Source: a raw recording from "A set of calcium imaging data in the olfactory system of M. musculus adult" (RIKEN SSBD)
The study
The authors use in vivo two-photon GCaMP imaging at several levels of the adult mouse olfactory system to compare activity during nasal airflow (natural breathing, artificial sniffing or continuous flow) and during odors at several dilutions.

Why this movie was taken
It is one of many recordings in that collection, not chosen for what it shows. A living, tracheotomized mouse expresses GCaMP3 (brighter when calcium rises) in olfactory bulb mitral/tufted cells; that these are dendrites in glomeruli is inferred. The odor, guaiacol 1:1000, is inferred from the file label. Artificial sniffing, one cycle per 0.6 s, is also inferred. Exposure lasts 12 s; its timing was not recorded, and onset near 55 s is inferred from other trials. Both panels show the same 410 x 24 µm strip (0.66 µm per pixel, enlarged 3x). Top: fluorescence. Bottom: blurred dF/F against the mean of 48-53 s (black no change, red to yellow to white increase, blue to cyan decrease). Frames are 0.104 s apart, each the mean of 3 scans, covering 48.0-75.8 s of an 81 s recording. No motion or bleaching correction.

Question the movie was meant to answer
Does calcium change along the strip around the odor exposure or with the sniff cycle, and if so where, when and in which direction?

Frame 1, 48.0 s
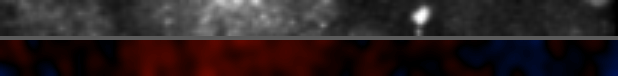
Mitral and tufted cells are the output neurons of the olfactory bulb. Each typically sends one apical dendrite into a single glomerulus, where its tuft receives glutamate from sensory axons that share one odorant receptor, while periglomerular and other local interneurons inhibit or shape that drive. Calcium entering active dendrites brightens GCaMP3. In other work, airflow alone can excite sensory neurons mechanically, so mitral/tufted cells may follow each sniff without odor. With the trachea bypassed, air is probably drawn through the nose every 0.6 s, and guaiacol should arrive near 55 s; the test is whether it adds to, or suppresses, that rhythm.

The system is now at pre-odor baseline. Two mottled territories, a broad bright one and a dimmer one at the end of the strip, are probably dendritic tufts of separate glomeruli, with dimmer tissue between and beyond them. The compact, very bright body with a thin stalk could be a tufted cell soma or a thick dendrite cut across; its brightness may reflect indicator level rather than activity. The brighter territory sits slightly above its own baseline mean, while part of the dim tissue beyond the bright body sits slightly below. That could be one phase of a sniff-locked fluctuation, but a single frame cannot separate this from noise or brain movement.

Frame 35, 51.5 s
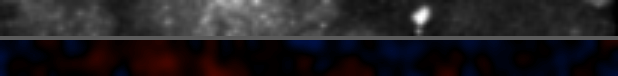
Airflow alone is already driving the mitral/tufted dendrites of the brighter territory: without odor, their calcium swings about 10% above and below its mean every 0.6 s. It peaks near 48.1, 48.6, 49.2, 49.9, 50.5 and 51.0 s with a low between each pair, and is rising again at 51.5 s. The period matches the presumed artificial sniff, so each inhalation probably makes sensory axons release glutamate and the calcium is cleared before the next. In other rodents, airflow excites sensory axons in about half of all glomeruli, to different degrees (PMC13116878).

The rhythm fills roughly 140 µm almost in unison, strongest in the core and the flank facing the dimmer territory, and stops at the borders. The dimmer territory and the dim tissue beyond the bright body swing only about 3%, while the gap and bright body show no clear rhythm. This confinement makes brain movement or unsteady light an unlikely cause. The territories probably carry receptors that differ in airflow sensitivity, although local inhibition could also damp the weak ones. The level averaged over each cycle stays flat, so this rhythm, rather than random wavering, is the background any guaiacol response must exceed.

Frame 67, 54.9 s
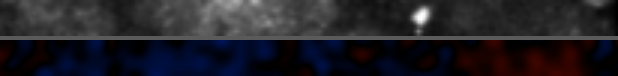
The mitral/tufted dendrites of the brighter territory keep following each presumed sniff, and their average calcium does not change before the odor. Peaks of about 9% come near 51.6, 52.3, 52.9, 53.4, 54.0 and 54.7 s, with lows of about 6 to 10% below the mean between them; at 54.9 s the tuft is falling toward the next low. Averaged over each cycle, the level stays within about 1% of baseline, so airflow-driven glutamate release and calcium clearance are in balance, without visible adaptation over these sniffs.

The rhythm remains confined to the territory, weakening toward the gap while the flank facing the dimmer territory swings almost as strongly as the core. At roughly 140 µm, the driven stretch may hold more than one glomerulus. The dimmer territory stays within about 5% of its baseline, and the bright body is steady.

The dim tissue beyond the bright body sits about 2-6% above baseline from 54.0 s. This could be a trace of guaiacol arriving early or a slow drift, but it is hardly beyond earlier fluctuations, so persistence must decide.

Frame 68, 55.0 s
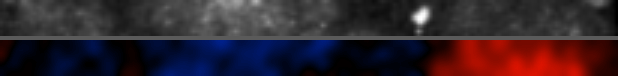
The mitral/tufted dendrites in the dim tissue beyond the bright body abruptly load with calcium, probably the first guaiacol response. Within one 0.1 s frame, a faint elevation becomes a clear increase over roughly 110 µm, well above the earlier wavering, and the raw fluorescence brightens there too. That size and the sharp edge near the bright body suggest a third glomerulus, so I would revise my earlier reading of this stretch as mere background: its tuft was probably just dim at rest.

The whole stretch rises together, with uneven strength, which fits many sensory axons of one receptor type releasing glutamate in the same inhalation. GCaMP3 lags calcium, so the faint elevation at 54.9 s may be the foot of this rise.

The other two territories stay slightly below baseline, within their earlier range, so lateral inhibition cannot be claimed. The steady bright body argues against movement. An unusually strong airflow response remains possible until later sniffs are seen.

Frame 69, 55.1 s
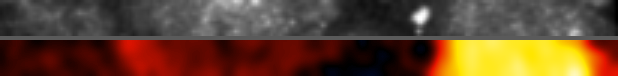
The third glomerulus, beyond the bright body, is still on the steep rise of its response: its mitral/tufted dendrites gain much more calcium within 0.1 s, and raw fluorescence now shows a mottled tuft where the tissue had been dim. The strong increase fills roughly 95 µm and falls off steeply near the bright body, supporting a single glomerulus driven by near-synchronous sensory input. Calcium entry through NMDA receptors and voltage-gated channels probably adds to the rise, while GCaMP3 smooths its true speed.

The other two territories now swing from slightly below to slightly above baseline, most clearly in the brighter territory's faint outer flank. The gap beside the bright body stays near baseline, arguing against a field-wide brightness change or light spreading from the third glomerulus. These dendrites may be receiving weak guaiacol drive or the ordinary airflow-driven input of the same inhalation; later sniffs must separate them. Neither territory shows suppression at this moment.

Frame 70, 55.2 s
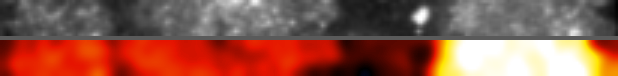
Guaiacol now probably recruits mitral/tufted dendrites in all three territories, about 0.1-0.2 s after the third glomerulus began its steep rise. The dimmer territory jumps from near baseline to a clear increase in one frame, and the brighter territory's elevation spreads from its outer flank across most of its width. Both now exceed their pre-odor wavering, which weakens the reading of ordinary airflow drive, though an unusually strong inhalation is not excluded.

A narrow strip between these two tufts rises less and the gap beside the bright body only faintly, so the gain follows the glomeruli. The faint gap signal may be sparse dendrites or out-of-focus light.

The third glomerulus still climbs, reaching the top of the display scale over much of its width. Its lead could reflect receptors more sensitive to guaiacol, so its axons fire earlier in the inhalation, but a weaker response would also take longer to become visible with GCaMP3. Excitation dominates; no territory is suppressed.

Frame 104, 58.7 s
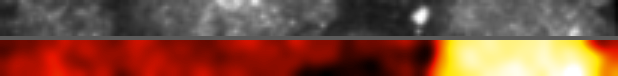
The guaiacol response peaks at the second sniff and then continues as a large 0.6 s rhythm on a falling level, while the odor is presumably still present. The dimmer territory's mitral/tufted dendrites reach about 75% above baseline at 55.9 s and 55% at the next peak, then 42-47% at each inhalation from 57.0 s, with lows near 17-20% by 57.5-58.6 s. The brighter territory's peaks fall from about 44% to 27% by 58.3 s. The third glomerulus exceeds the display scale at its peaks until about 57.7 s, but its raw fluorescence also peaks at the second sniff and at 58.3 s still shows about three quarters of that gain.

Renewed excitation at every inhalation for six sniffs makes a single strong inhalation an unlikely cause and strengthens the odor reading. The dimmer tuft, almost silent to airflow, now cycles strongly, so each inhalation probably delivers guaiacol to its sensory neurons. Receptor adaptation in those neurons probably contributes to the falling peaks, as in longer exposures elsewhere (PMC4585128); periglomerular inhibition of axon terminals could add to it. The bright body and gap rise by only about 15% at most, partly perhaps from stray light, so these changes are not field-wide. No territory falls below baseline.

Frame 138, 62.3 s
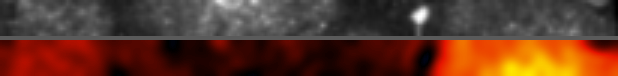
The sniff-locked guaiacol response now diverges between territories: the dimmer one is sustained while the other two weaken. At every inhalation the dimmer territory's mitral/tufted dendrites return to about 44-48% above baseline and sink to 16-21% between, with no further loss after its early decline. The brighter territory's peaks shrink from about 26% at 58.8 s to 13% at 61.7 s, and its lows begin to touch or cross baseline by 61.5 s. The third glomerulus remains the most active, but its peaks fall from about 140% to 93% and its lows from 86% to 49%, and by 62.3 s it is climbing toward its next peak.

Because the animal is presumably receiving the same sniff throughout, weaker inhalations should reduce all three territories; the dimmer tuft's constancy argues against that. Sensory-neuron adaptation and presynaptic inhibition probably reduce the input to different degrees, set by each glomerulus's receptor and local circuits.

The brighter territory's small negative patches are low points of its rhythm and do not show lasting suppression. The one beside the bright body probably reflects a sideways tissue shift of about half a micrometre, since the body has moved slightly.

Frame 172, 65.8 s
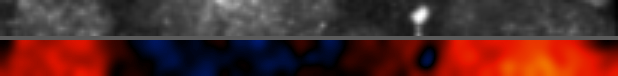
The dimmer territory is still driven undiminished at each inhalation, while the brighter territory's odor-evoked gain almost disappears. The dimmer tuft's mitral/tufted dendrites peak at about 47-50% on every cycle and fall to about 20-24% between. The brighter territory's peaks shrink from about 14% to 6% and its lows deepen from -2% to -7%, bringing its cycle average from about 7% down to 1%. The patchy falls below baseline at 63.4-63.9 and 65.7-65.8 s are the low points of this rhythm, as airflow also produced before odor, so odor-evoked suppression is not established.

The brighter swing, now about 13% from low to peak, is nevertheless smaller than before odor, when it was nearly 20%. Its input has probably adapted, or local interneurons driven by the active glomeruli hold it back.

The third glomerulus declines slowly, its peaks going from about 87% to 70-75% and its lows from 44% to 35%. Different receptors adapting at different rates would explain why three glomeruli sharing the same sniffs retain so unequal a response. At 65.8 s the brighter and third territories are near a low and the dimmer tuft has also sunk; what each does after the expected offset near 67 s should help separate lost input from active inhibition.

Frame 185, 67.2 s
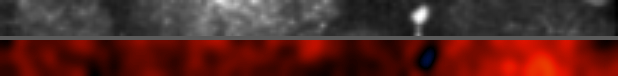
Guaiacol drive fails between one inhalation and the next, while airflow drive continues. The third glomerulus is excited with each sniff, peaking near 66.0 and 66.6 s, and the dimmer territory peaks with it or within a frame, at 66.1 and 66.6-66.7 s. That short lag agrees with its later start at odor onset and may reflect slower or weaker sensory input. The next peak, due near 67.2 s, never comes in either: the dimmer tuft's calcium slides from about 46% at 66.7 s to 3% above baseline, and the third glomerulus from about 70% to 22%.

The brighter territory instead reaches its clearest peak of this interval, about 11% at 67.1 s, after ordinary peaks of about 6% at 66.0 and 66.6 s, and is already declining at 67.2 s. Its mitral/tufted dendrites followed airflow without odor, so their persistence shows that sniffing has not stopped. The stronger peak could mean that inhibition from the two odor-driven glomeruli is lifting. Loss of odor-selective drive about 12 s after the first response fits the end of the exposure. The signal still left in the third glomerulus probably includes calcium clearance and GCaMP3 decay.

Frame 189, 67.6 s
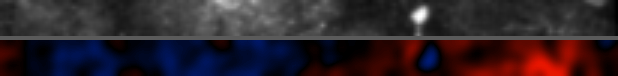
The brighter territory goes through an ordinary airflow trough while the dimmer one loses the last of its odor drive. The brighter tuft's mitral/tufted dendrites sink from about 7% above baseline at 67.2 s to 6% below at 67.4 s and have begun to recover by 67.6 s. A fall of about 0.3 s from the 67.1 s peak fits half a sniff cycle, and the depth is no greater than its troughs before odor, so this low needs no added inhibition.

The dimmer territory crosses baseline between 67.3 and 67.4 s and settles about 4% below. It hardly followed airflow before odor, so its fall is better explained by the end of guaiacol input than by sniff phase; adapted sensory neurons or lingering local inhibition could hold it slightly low.

The third glomerulus declines without a visible sniff peak, from about 22% to 14% above baseline. The fall is slowing, although in solution GCaMP3 itself decays with a half-time of roughly 0.13 s at body temperature (from PMC4630588). Residual calcium, persistent firing or leftover guaiacol therefore probably contributes to the remaining excess.

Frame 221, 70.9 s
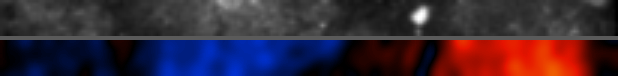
The glomeruli reverse their relation to airflow after guaiacol presumably ends: the third begins to follow the sniff while the brighter one sinks and its rhythm shrinks. The third glomerulus shows almost no peak at 67.8 s and falls to about 8% by 68.2 s. Its mitral/tufted dendrites are then excited near 68.4, 69.0, 69.6, 70.3 and 70.9 s, each peak stronger than or similar to the last, from about 20% to 30%, returning to 7-10% between. Before odor this tuft swung only about 3%.

Slow GCaMP3 decay cannot produce such peaks. Guaiacol washing out of the nose should weaken from sniff to sniff, so their growth favours returning excitability, sensitized airflow input or relief from post-odor inhibition; odor released late from the mucosa remains possible.

The brighter territory still peaks 7% above baseline at 67.8 s, then its cycle average slides to about -14% by 70.9 s. Its flank facing the dimmer territory keeps a strong rhythm and briefly regains baseline at each peak, so the loss falls mainly on the core and the flank may belong to another dendritic population. Lasting inhibition or reduced sensory drive could cause this; slow focus drift is possible, although the bright body stays steady in brightness. The dimmer territory stays about 4-8% below baseline without a clear cycle.

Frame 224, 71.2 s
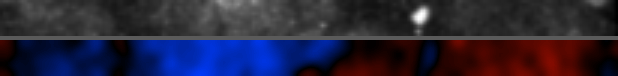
The third glomerulus goes through the falling phase of its current sniff cycle: its mitral/tufted dendrites drop together from about 30% above baseline at 70.9 s to 10% at 71.2 s, the last excess lingering toward the far half. Half a presumed 0.6 s cycle fits this descent, as sensory glutamate release wanes after the inhalation and calcium is cleared. The low is close to those between the preceding peaks, so the tuft is pausing between inhalations and has not lost its renewed drive. A fall of about two thirds in 0.3 s also shows that GCaMP3 can follow this rhythm, although it must still smooth the true calcium change.

The brighter territory reaches its own trough slightly earlier, going from about 12% to 17% below baseline by 71.1 s and already turning at 71.2 s. Its small cycle rides on a lowered level, so a sniff trough alone cannot explain the dip; lasting inhibition, adapted input or focus drift remain possible. The dimmer territory falls only from about -4% to -7%.

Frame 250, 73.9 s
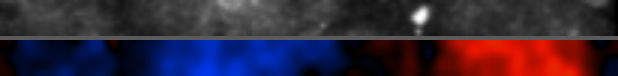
The third glomerulus is re-excited at every presumed sniff for nearly 3 s, well after guaiacol presumably ended. Its mitral/tufted dendrites peak near 71.5, 72.0, 72.6, 73.3 and 73.9 s at about 21-25% above baseline, and return to 5-7% at 71.8, 72.4, 73.0 and 73.6 s. The lows are only slightly above the level of the gap tissue, so little steady excitation remains between inhalations. Sensory axons probably release glutamate in synchrony at each inhalation. The peaks no longer grow, but neither do they fade as expected of simple odor washout; sensitized airflow drive could sustain them, and slowly released guaiacol is not excluded.

The brighter territory also cycles, between about 11-13% and 18% below baseline. Its core now swings only about a third as much as before odor, whereas the flank facing the dimmer territory keeps most of its rhythm and returns to baseline at its peaks. Sniff phase cannot explain this lowered level. Inhibition or adapted input concentrated on the core could do so, and a focus change would also need to spare the flank. The dimmer territory remains about 4-8% below baseline with only a weak cycle.

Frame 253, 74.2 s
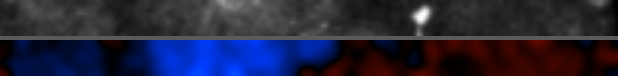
The third glomerulus goes through another rapid loss of calcium, as at 70.9-71.2 s. Its mitral/tufted dendrites weaken across the whole tuft in successive 0.1 s steps, from about 25% above baseline at 73.9 s to 6% at 74.2 s, leaving only a faint, patchy excess. The two falls start 3.0 s apart, or five presumed 0.6 s sniffs with the intervening cycles present, which supports sniff-locked drive: sensory glutamate release probably wanes between inhalations while pumps and exchangers clear calcium.

At this low the third glomerulus is hardly more elevated than the gap tissue, so any residual guaiacol or sensitization probably acts mainly through the inhalation-linked peaks.

The bright body moves sideways by about 0.4 µm at 74.1-74.2 s, a brief tissue shift too small and too isolated to explain a fall that recurs every cycle.

The brighter territory deepens from about 13% to 18% below baseline by 74.1 s and then levels off, a weak rhythm on a lowered level. The dimmer territory stays about 6% below without a clear trend.

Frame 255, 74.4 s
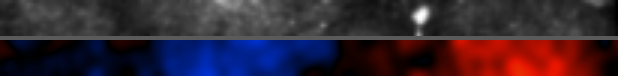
The third glomerulus is excited again on the sniff schedule: its mitral/tufted dendrites go from about 6% above baseline at 74.2 s to 22%, nearly tuft-wide, at 74.4 s in two 0.1 s steps. With the last peak near 73.9 s, a fall and return fit one presumed 0.6 s cycle. The next inhalation probably triggers synchronous glutamate release from its sensory axons, whether through airflow alone or residual guaiacol. The rise fills roughly 85 µm with a sharp near edge, while the gap tissue and bright body barely change, so the small sideways shift at 74.1-74.2 s is unlikely to be the main cause.

The brighter territory's dip becomes shallower in the first step, from about -17% to -12%, and then holds, and the dimmer territory edges toward baseline. Rapid lateral inhibition from the third glomerulus should deepen these dips as it rises; instead they ease first, favouring shared sniff input on a slowly lowered level.

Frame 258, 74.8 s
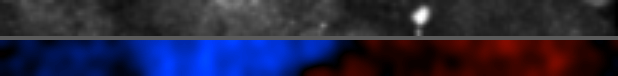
The mitral/tufted dendrites enter the falling half of another sniff cycle: the third glomerulus holds about 21% above baseline for 0.1 s after 74.4 s, drops to 15%, and is down to 9% at 74.8 s. The previous fall reached a similar level 0.6 s earlier, in keeping with the rhythm it has followed since shortly after presumed odor offset. Sensory glutamate release probably wanes after the inhalation while calcium is cleared.

The brighter territory falls from about 11% to 18% below baseline in the same interval, starting one frame before the third. Its dip spreads about 20 µm into the flank facing the dimmer territory because that flank has its own strong cycle, near baseline at each peak and well below at each trough. The dimmer territory sinks only slightly. The bright body and gap tissue stay nearly steady, so field-wide dimming is unlikely. This joint fall supports a shared rhythm on a lowered level, with sniff input waning slightly earlier in the brighter territory. Interneurons recruited at the third's peak could also deepen the fall, but they cannot easily explain why it starts first.

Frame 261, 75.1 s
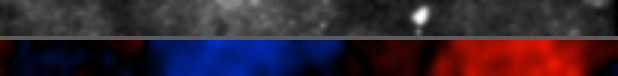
The third glomerulus is driven by the next sniff. Its mitral/tufted dendrites bottom out at about 5% above baseline at 74.9 s, then load with calcium in two 0.1 s steps to 22% across roughly 90 µm at 75.1 s. The previous rise reached this level at 74.4 s, so another cycle of about 0.6 s fits synchronous sensory glutamate release at each inhalation, still working about 8 s after guaiacol presumably ended. The gap tissue barely changes, so a general change in light or focus is unlikely.

The brighter territory starts recovering first. By 74.9 s its dip is shallower and has withdrawn from the flank facing the dimmer territory, which itself moves toward baseline. The brighter territory then eases further, to about 10% below baseline, and stays below. Recovery before and during the third's rise favours shared sniff input, arriving slightly earlier here, on a lowered level. Delayed inhibition fading after the third's previous peak could also time it this way, so inhibition remains possible.

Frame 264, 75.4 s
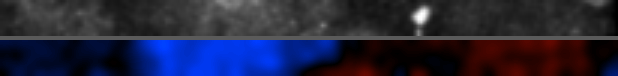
The mitral/tufted dendrites enter another falling phase, and the third glomerulus again loses most of its calcium signal, in even 0.1 s steps from about 22% above baseline at 75.1 s to 17%, 11% and 6% at 75.4 s. What remains is patchy and little above the gap tissue. The previous fall reached this depth about 0.5-0.6 s earlier, so sensory glutamate release probably still waxes and wanes with each sniff while calcium is cleared between inhalations.

The brighter territory sinks in the same steps, from about 10% to 18% below baseline, its dip spreading back into the flank facing the dimmer territory, which falls only slightly. Such simultaneous decline fits shared waning drive on a lowered level, though inhibition recruited at the third's peak could still add to it.

Movement is an unlikely source of the cycle: the stalk's visibility does not follow the sniff, sideways shifts of the bright body are at most a few tenths of a micrometre, and the gap tissue is nearly flat while both neighbours swing.

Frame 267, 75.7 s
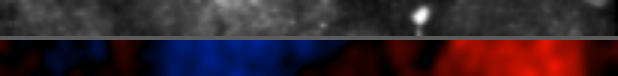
The next sniff re-excites the third glomerulus: its mitral/tufted dendrites stay low, about 7% above baseline, through 75.5 s, then load with calcium in two 0.1 s steps to about 22% across roughly 100 µm. This comes about 0.6 s after the 75.1 s rise, so synchronous glutamate release at each inhalation still probably drives the tuft nearly 9 s after guaiacol presumably ended. Whether residual odor or sensitization amplifies airflow drive remains open.

The brighter territory again recovers one frame earlier. By 75.5 s its dip is much shallower and has left the flank facing the dimmer territory, which also nears baseline; it then eases to about 7% below and levels off, its shallowest peak for several cycles. The repeated lead favours earlier sniff input here, although inhibition fading after the third's last peak would time it similarly.

The stalk stays visible and the gap nearly steady during the rise, so tissue movement is not its main cause, though a small dip beside the bright body leaves slight motion possible. The brighter territory's lasting deficit may be starting to lift; inhibition and adapted input both fit a slow recovery.

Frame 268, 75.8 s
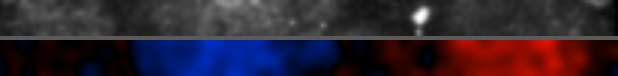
The brighter territory's mitral/tufted dendrites begin their next falling phase while the third glomerulus is still near its peak. The brighter dip deepens from about 7% to 11% below baseline and reaches back into the flank facing the dimmer territory, whereas the third loses only a little calcium, from about 22% to 18%, mainly toward its far edge. As at 74.7 s, the brighter territory falls about a frame ahead, which fits sniff input that arrives and wanes slightly earlier there; fast inhibition recruited by the third's peak would look much the same. The dimmer territory is back at baseline and the bright body is steady, so light is not being lost field-wide.

The recording therefore closes with odor excitation gone from two territories, while the third is re-excited about every 0.6 s far more strongly than before odor. Airflow drive, perhaps boosted by residual guaiacol or sensitization, probably sustains that rhythm. The brighter territory oscillates on a lowered level although the fine pattern of its tuft again closely matches the pre-odor one. Focus drift is therefore a weaker explanation than lasting inhibition or adapted input, though without motion correction it cannot be excluded.

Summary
Mitral/tufted dendrites take up calcium when sensory axons release glutamate in their glomeruli; local interneurons restrain this drive. Of three territories, probably separate glomeruli, only the brighter one followed airflow strongly before odor, swinging about 10% either side of its mean every 0.6 s. At 55.0 s the third, barely visible at rest, began a steep rise; by 55.2 s the other two had joined, probably marking guaiacol's arrival. The response peaked at the second sniff and then recurred with every inhalation in all three. Its decline was uneven, as expected from adaptation and presynaptic inhibition: the brighter territory's cycle average reached baseline by about 65-66 s, the third kept about a third of its peak gain, and the dimmer held peaks near 45-50% until 66.7 s. The peak due near 67.2 s was absent from the dimmer and third territories while airflow still drove the brighter one. Afterwards the third, quiet for about two cycles, was re-excited with every sniff from 68.4 s. The brighter territory sank to about 15% below baseline with a smaller rhythm, while the dimmer stayed slightly below until it neared baseline at the end.

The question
Yes, both occur. Calcium rises around the inferred odor time: first in the third glomerulus (55.0-55.1 s), then in the other two (55.1-55.2 s), with rises of only about 15% or less in the gap and bright body. It falls near 67 s. The 12 s duration fits the exposure, but odor timing and identity were not recorded. A cycle of 0.60 s is also clear: mainly in the brighter territory before odor, in all three during odor, and mainly in the third and the brighter territory's flank afterwards. Its match to the artificial sniff is inferred because airflow was not recorded. The late decrease in the brighter territory (from about 68 s) recurs in three other trials at this site and recovers between trials, so random drift is unlikely, but its cause is unresolved.

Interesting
1. The glomerulus dimmest at rest and nearly silent to airflow responds first and most strongly to guaiacol. Its receptor may be more sensitive to guaiacol, although low resting fluorescence enlarges dF/F and a larger signal is detected sooner. The lead of about one frame repeats in all four trials; its cause is uncertain. Dilution series with faster imaging would test it.

2. The airflow-driven brighter territory loses its odor excitation first, then falls below baseline after offset, its core keeping only about a third of its earlier rhythm while one flank keeps most of it. Interglomerular inhibition or adapted airflow input could do this; the flank may be a separate dendritic population. The decrease is reproducible, its mechanism open. A structural reference channel, no-odor trials and GABA receptor blockade would help.

3. The third glomerulus becomes sniff-locked only after odor: its swing is about 16% compared with 3% before, it grows over the first cycles and lasts to 75.8 s, and it is similar in the other trials. Growth followed by a plateau is hard to explain by simple odor washout, so sensitized airflow input is plausible, but odor released slowly from the mucosa is not excluded. The brighter territory leads it by just under 0.1 s. Recorded airflow, odor-sensor measurements and clean-air trials would test this.

